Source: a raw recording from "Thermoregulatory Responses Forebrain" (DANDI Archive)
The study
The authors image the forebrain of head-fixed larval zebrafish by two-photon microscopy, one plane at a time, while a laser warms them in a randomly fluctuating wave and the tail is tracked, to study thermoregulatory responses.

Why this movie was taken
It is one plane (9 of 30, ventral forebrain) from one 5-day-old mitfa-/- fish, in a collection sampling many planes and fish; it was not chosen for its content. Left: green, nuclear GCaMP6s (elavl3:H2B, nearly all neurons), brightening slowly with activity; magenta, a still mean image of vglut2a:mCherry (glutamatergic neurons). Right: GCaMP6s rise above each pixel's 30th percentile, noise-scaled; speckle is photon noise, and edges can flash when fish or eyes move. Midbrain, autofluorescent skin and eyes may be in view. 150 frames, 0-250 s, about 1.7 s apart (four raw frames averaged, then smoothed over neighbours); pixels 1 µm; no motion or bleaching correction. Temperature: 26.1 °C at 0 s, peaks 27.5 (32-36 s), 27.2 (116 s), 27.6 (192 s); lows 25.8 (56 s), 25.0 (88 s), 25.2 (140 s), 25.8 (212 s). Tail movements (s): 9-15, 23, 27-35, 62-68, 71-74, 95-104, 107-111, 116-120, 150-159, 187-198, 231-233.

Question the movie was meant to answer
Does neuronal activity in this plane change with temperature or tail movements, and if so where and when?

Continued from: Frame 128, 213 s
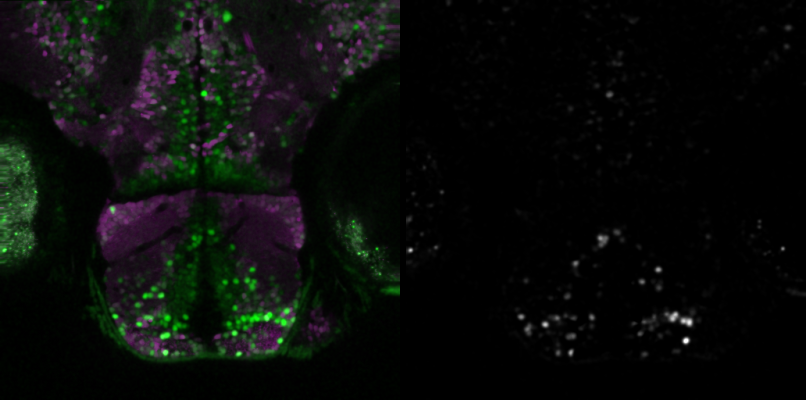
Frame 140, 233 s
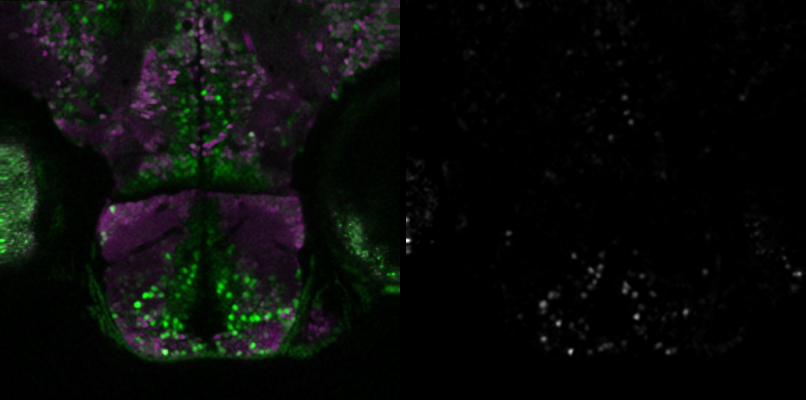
The larva's telencephalon hands activity from the rostral set to the medial set as temperature turns up from its 212 s low. The caudal midline cluster is almost gone by 216 s, and the neurons near both bulbs fade gradually to 223 s, as expected if falling temperature had driven them. One neuron just rostral to the cleft peaks alone at 220 s and decays, probably a spontaneous burst.

From 223 s a compact medial neuron climbs, and by 230 s neighbours join on both sides of the midline, before the bout at 231 s, while temperature rises from 25.8 °C at 212 s to 26.5 °C at 228 s. Medial groups also rose before swimming at 5-8 and 176-186 s, both during warming, so this third case supports rewarming or movement preparation over feedback from swimming. Retinal spots change from 227 s, however, and by 233 s the strongest medial cell has faded while a close neighbour peaks, so a small tissue shift may contribute.

The paramedian diencephalon stays quiet through early rewarming; only a few weak midline cells appear by 233 s, so any swim-related recruitment is slight so far. The bright midline neuron dims only slightly with this brief bout.

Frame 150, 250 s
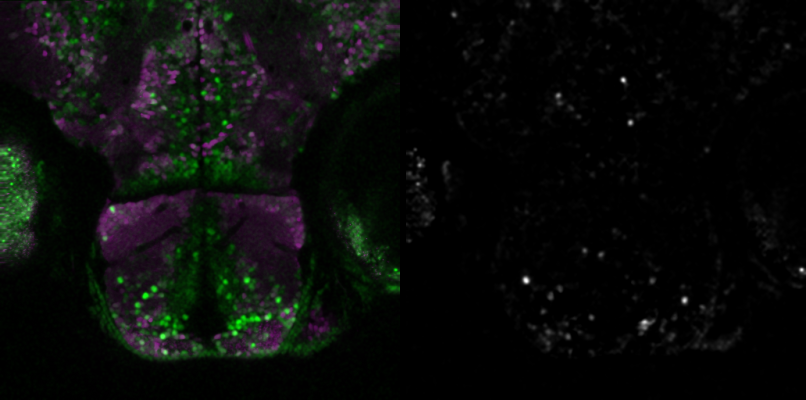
The larva's forebrain quietens after the brief 231-233 s bout, then a few neurons activate without further recorded tail movement. The medial telencephalic set, raised before and during swimming, is mostly gone by 237-238 s, and the remaining rostral cells weaken by 242 s. In the diencephalon, a few midline cells peak weakly at about 235 s, so this short bout produces at most a small version of the earlier post-swim bursts. The bright midline neuron dips by only about a quarter and recovers by 238 s.

From about 240 s, two compact diencephalic neurons beside the midline strengthen to 250 s, with a weaker group across it. A lateral telencephalic cell climbs from 245 s, joined by another on the opposite side and a rostral cluster. Temperature slips from 26.6 °C at 240 s to 26.2 °C at 248 s, so the rostral rise again accompanies cooling; spontaneous activity is also plausible. The lateral cell is the one that was strongest at 79-86 s, and the skin and eye pattern drifts back toward its position then, so displacement may help bring it into view.

The pallial edge cell that peaks at 237-238 s is gone by 242 s as its doublet becomes one spot, so a plane shift probably contributes. Less averaging may exaggerate the last frame.

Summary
Calcium entering active forebrain neurons reaches H2B-GCaMP6s in their nuclei, so the reporter shows bursts smeared over seconds, with half-times here of about 5-8 s. Activity moves between three sets of neurons. Paramedian diencephalic cells, probably thalamic and perhaps preoptic, burst around longer swimming bouts, peaking at about 15, 35, 69, 99, 159 and 198 s, mostly as the bout ends; a largely different diencephalic set flares without swimming at 136 and 208 s. Medial telencephalic cells, probably subpallial, are raised near 10, 32, 64, 97-116, 149-158, 176-193 and 230 s, with warmth and with swimming. A rostral telencephalic set near the olfactory bulbs, often with a caudal midline cluster, rises in most cooling periods: near 40-50, 72-87, 122-144 and 196-213 s. One bright neuron beside the diencephalic midline runs opposite to swimming, dimming in every longer bout. Abrupt changes in retina and skin, largest at 87-94 and 193-198 s, show that tissue movement accounts for part of the telencephalic switching.

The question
Yes, with both, in different places. The rostral telencephalon and caudal midline cluster follow the rate of temperature change: their signal correlates negatively with it (r about -0.7 to -0.8) and hardly with temperature itself or swimming, fading as cooling slows. The medial telencephalon correlates with temperature (r about 0.6) and with swimming (r about 0.7), which coincide too often to separate, although its rises at 5-8, 176-186 and 223-230 s begin during warming before tail movement. The paramedian diencephalon is tied to swimming (r about 0.65) more than to temperature (r below 0.4). Skin brightness also changes with cooling, so tissue displacement may contribute; measures of skin and eye position predict these signals less well than temperature and swimming do. Several bouts end near temperature peaks, so one fish and uncorrected movement prevent causal conclusions.

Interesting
First, the bright midline diencephalic neuron behaves like a swim-off cell (r = -0.78 with swimming). It falls within seconds of swim onset, stays low through the bout and recovers within about 5 s. Its fall at 188-193 s precedes the tissue shift, while its neighbours brighten, so inhibition is likelier than displacement. Moderate confidence, because it also dims in part at 57-60 and 81-88 s without swimming. Identifying it with gad1b and neuropeptide markers, and stimulating or silencing it during rest, would test whether it helps hold the larva still.

Second, the same diencephalic neurons burst in all six bouts lasting at least 6 s, and cell-by-cell patterns at 70 and 198 s match closely (r = 0.95). The five bouts of 4 s or less give little: small rises at 121 and 235 s and none clearly after the other three. The ensemble may integrate sustained swimming or arousal, though some short bouts follow long ones, so refractoriness could explain it. Recurrence is fairly certain, the duration rule is not; evoked bouts of varied length and spacing at constant temperature would test it.

Third, medial and rostral telencephalic sets alternate as if opposing, warmth-related and cooling-related. The cooling link is the stronger one here, and one of two other larvae compared also shows a rostral rise in cooling (r about -0.4), but the medial warming link recurred in neither. Moderate confidence for cooling, low for warmth. Repeated temperature ramps in paralysed fish, with a simultaneously recorded structural channel, would separate firing from displacement.

